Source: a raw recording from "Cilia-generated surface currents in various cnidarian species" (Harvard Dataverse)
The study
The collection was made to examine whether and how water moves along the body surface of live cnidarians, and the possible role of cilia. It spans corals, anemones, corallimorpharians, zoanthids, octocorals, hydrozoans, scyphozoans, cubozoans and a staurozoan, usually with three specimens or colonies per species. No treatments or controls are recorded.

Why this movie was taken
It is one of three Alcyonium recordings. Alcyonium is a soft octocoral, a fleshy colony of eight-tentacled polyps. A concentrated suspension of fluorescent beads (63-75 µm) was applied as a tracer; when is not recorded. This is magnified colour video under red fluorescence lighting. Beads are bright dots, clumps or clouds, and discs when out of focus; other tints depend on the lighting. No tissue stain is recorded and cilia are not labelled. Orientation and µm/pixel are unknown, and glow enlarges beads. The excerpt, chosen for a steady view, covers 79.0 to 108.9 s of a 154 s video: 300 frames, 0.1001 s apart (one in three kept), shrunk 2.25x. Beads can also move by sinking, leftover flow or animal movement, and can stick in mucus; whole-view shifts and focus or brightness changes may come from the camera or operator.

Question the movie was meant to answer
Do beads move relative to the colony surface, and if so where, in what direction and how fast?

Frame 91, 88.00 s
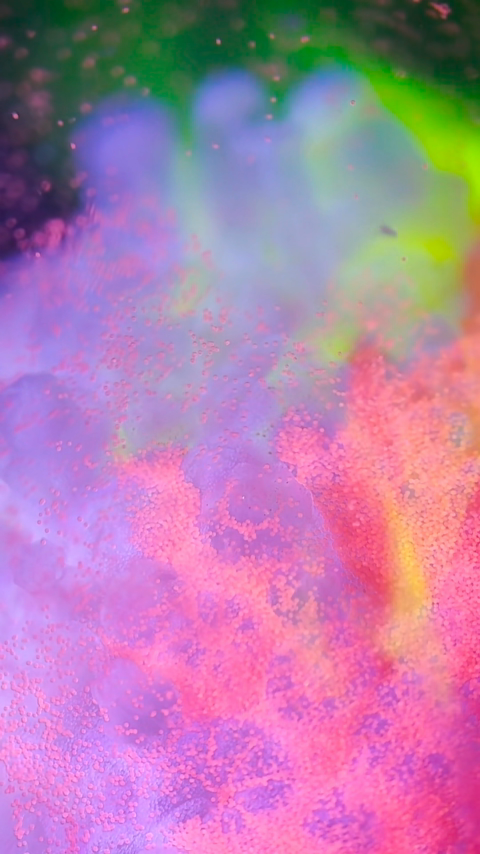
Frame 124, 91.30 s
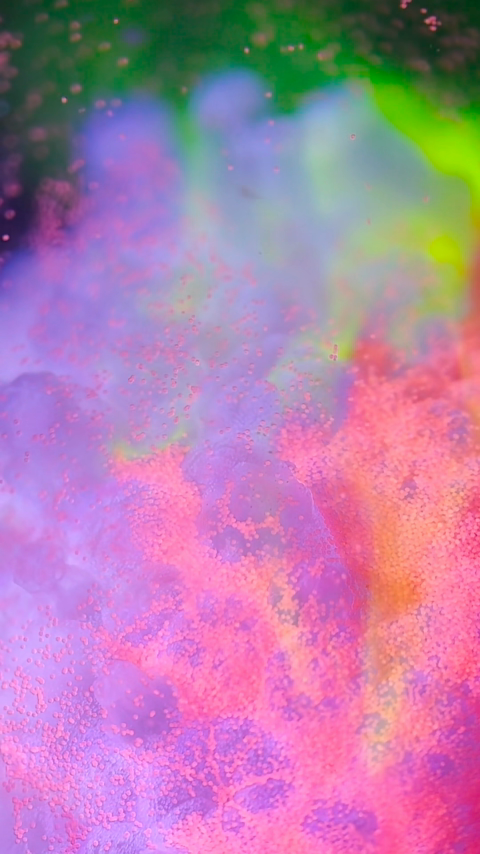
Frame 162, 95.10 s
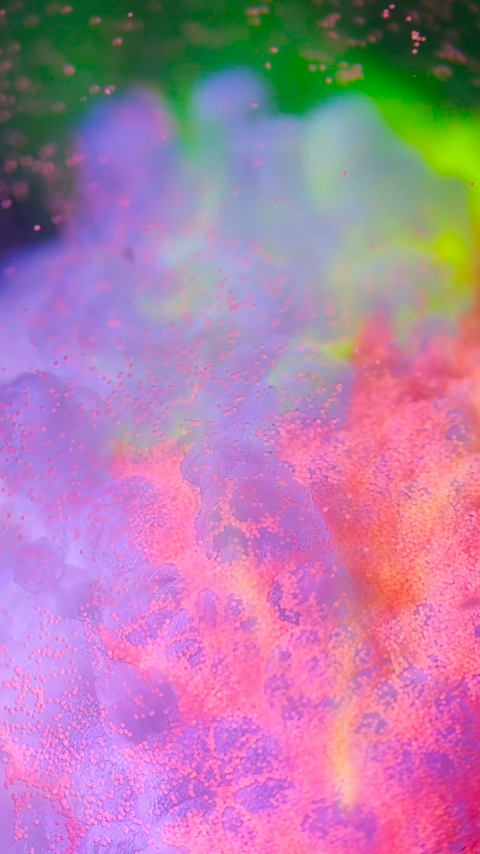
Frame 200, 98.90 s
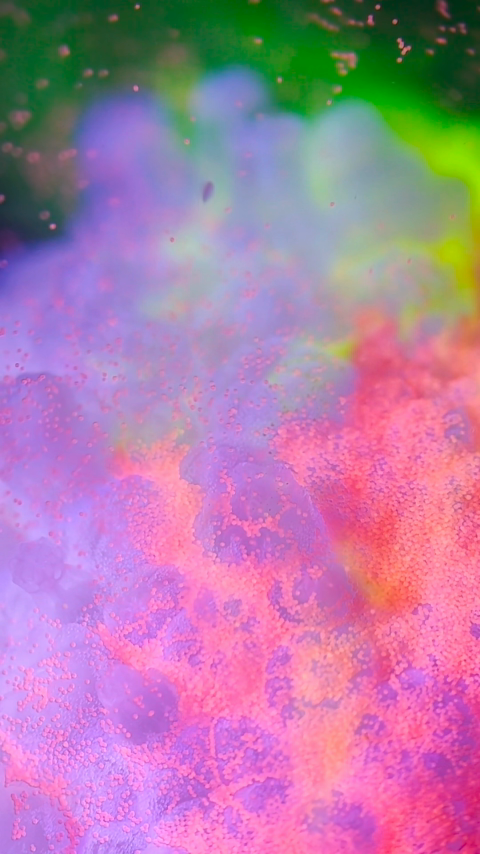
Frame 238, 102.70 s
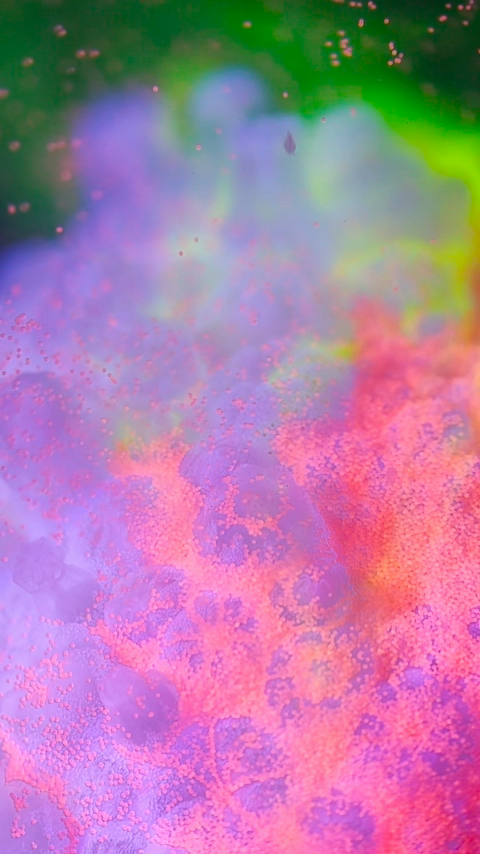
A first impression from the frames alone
One lobe pulls back quickly by itself, then shrinks slowly and does not re-extend. Seen: the lobe's tip drops toward the colony from about 89.9 s, mostly within the first 1-1.5 s, then retreats more slowly until about 98.9 s. The cleft beside it widens, while the two neighbouring lobes and the mound hold position, so camera shift and focus cannot explain it. Established: octocoral polyps and tissues have retractor muscles and hydraulic support. Inference: a fast muscular phase is followed by slow deflation as canal fluid redistributes. The response stays local even though octocoral colonies can conduct excitation. Bending out of view remains possible.

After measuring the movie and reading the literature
One soft-coral lobe pulls back in jerks
In one soft coral dusted with tracer beads, one of three finger-like lobes at the edge of the view suddenly drew back in at least two jerks, probably three, and stayed short for the rest of the clip while its two neighbours did not draw back.

Limits first. This is one event, in one of three lobes, in one of three movies. The tests that would settle cause and geometry, namely a second view, controlled touching and the full-rate video, cannot be run here. One check went against my first reading: a marker inside the lobe shows the first two pulls but not the third.

One finger of this soft coral does pull back by itself. The rightmost of three distal lobes stands nearly still for about seven seconds, then between frames 109 and 112 (about 89.8-90.1 s) its tip starts toward the colony at about 20 px/s. It retreats about 43 px in all, 90% of it by frame 200, and does not return. The other two lobes do not retreat and the lower colony stays put. Edge sharpness is little changed. Camera shift and refocusing are excluded.

The first reader's 'fast, then slow' is too smooth. The retreat restarts. Two pulls, near 89.9 and 91.7 s, appear in 11 of 11 narrow columns and in the lobe's interior shading. A weaker third, near 95.0 s, appears in 10 of 11 columns but only at the tip. Smooth curves miss these steps. Could the processing have made them? Averaging no, since single columns agree. The excerpt's one-in-three frames cannot create them but limit timing to about 0.1 s, and the clip's end limits 'does not re-extend' to 108.9 s. Compression is the concern: pulls 2 and 3 begin within one frame of refreshes (chance of at least two of three, 0.15), and pull 3's jump is hardly larger than the biggest at a refresh in a control lobe (4.2 against 3.9 px/s). Projection cannot tell shortening from bending in depth.

Renewed acceleration suggests repeated muscle activation rather than one twitch and a leak. That is inference; neither muscle nor nerve was observed. Grading of movement from base to tip fits shortening.

The trigger is unknown. Beads lie over the tip at the first pull and near the second, but not at the third, and strong bead crossings at other times gave no clear pull. A small dark swimmer crossed the lower lobe just before the start. Contact cannot be judged for either.

Neither other Alcyonium movie repeats it, one being usable for only ten seconds. The source paper, PMC13111671, reports no octocoral surface currents; the passages I read do not describe this withdrawal. The nearest result opened is polyp retraction after particles in a stony coral, scored hourly. What remains new is only the jerky time course, n = 1: an ordinary behaviour of a known kind.

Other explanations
1) Active bending or tilt in depth. Needs a second view, not available. Edge width is not lastingly changed and displacement is graded along the axis; neither excludes it. About 15%.
2) Camera, focus or operator: neighbours and lower colony static. <2%.
3) Codec making the steps. Onsets lie 2.5, 0.75 and 1.0 frames from periodic refreshes; by chance 2 of 3 within one frame happens with P=0.15. Velocity jumps at refreshes: right lobe +7.9 (pull 2) and +4.2 px/s (pull 3); control lobes reach 3.9 (left). So the refresh test does not clear pull 3. Withdrawal and pull 1 safe; pull 2 about 5-10% at risk; pull 3 about 30%.
4) Beads distorting the edge. Pull 1 is present in columns with little bead signal (7-17), pull 3 where it is 0-20. No column was bead-free during pull 2 (15-40), so there it rests on the interior marker. With red added to the edge signal, false peaks appear at frames 56, 80-82 and 205, so that channel is unreliable.
5) Bead contact as trigger. Clusters are at the tip in projection at pull 1 and near pull 2, none at pull 3; weaker ones passed earlier, and strong ones at frames 4-10 and 218-230, without a clear pull. Depth unknown. About 25%.
6) A dark swimmer crosses the lower lobe at frames 96-104, just before pull 1. Depth unknown. About 15%.
7) Spontaneous about 35%; rest unknown.

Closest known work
NEAREST OPENED: PMC8795188 (passages opened): microplastics or sediment almost double the proportion of retracted polyps in a stony coral in the first hour. Same: polyp retraction with particles. Different: hourly proportions, another subclass, no kinetics. What is left as new: only the seconds-scale, multi-pull time course of one lobe in one Alcyonium, n = 1.
PMC13111671 (passages opened): source paper; no octocoral surface currents, well-developed musculature; no withdrawal kinetics.
PMC7287070 (passages opened): GLWamide peptides induce polyp contraction in a stony coral; scored present or absent.
PMC8520688 (passages opened): expanded versus contracted polyps in Alcyonium acaule by season; same genus, no fast behaviour.
PMC6625502 (passages opened): octocoral polyp expansion and particles; passages obtained were references only.
PMC13245902 (abstract only, not opened): whole-body contraction of coral larvae at light-off.
Background knowledge, not retrieved: stepwise anthozoan contraction under successive conducted pulses, and local polyp withdrawal in octocorals, are classical; the older papers are outside the searchable set, so not finding a match is weak evidence of novelty.

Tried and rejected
Smooth fast-plus-slow fit: double exponential rms 1.04 px, single 1.18 px; both miss the steps. I did not fit a model with three steps over the whole trace, so no formal model comparison was made.
Against my reading: interior band shows no third pull; onsets 2 and 3 lie within one frame of refreshes and pull 3's jump (4.2) is hardly above the control lobes' largest (3.9 px/s); a shoulder at 138-142 and small peaks at 219-234 in some columns (coinciding with strong bead signal) blur the count of three.
Failures: tip patch correlation after frame 125; strip-profile tracking; lobe width (threshold hit the window edge); the column-averaged trace in a check jumps after frame 200 (false peak at 255, apparent -5.1 px for 178-218), so only its frames up to 178 are used.
A middle-lobe edge jump near frames 104-108 (about 4-5 px outward, then back) remains without a tested cause; beads are my guess. The left lobe's 10 px advance could be fluid shift or a bead/background effect; not claimed. Bead crossing as a proven trigger: rejected.

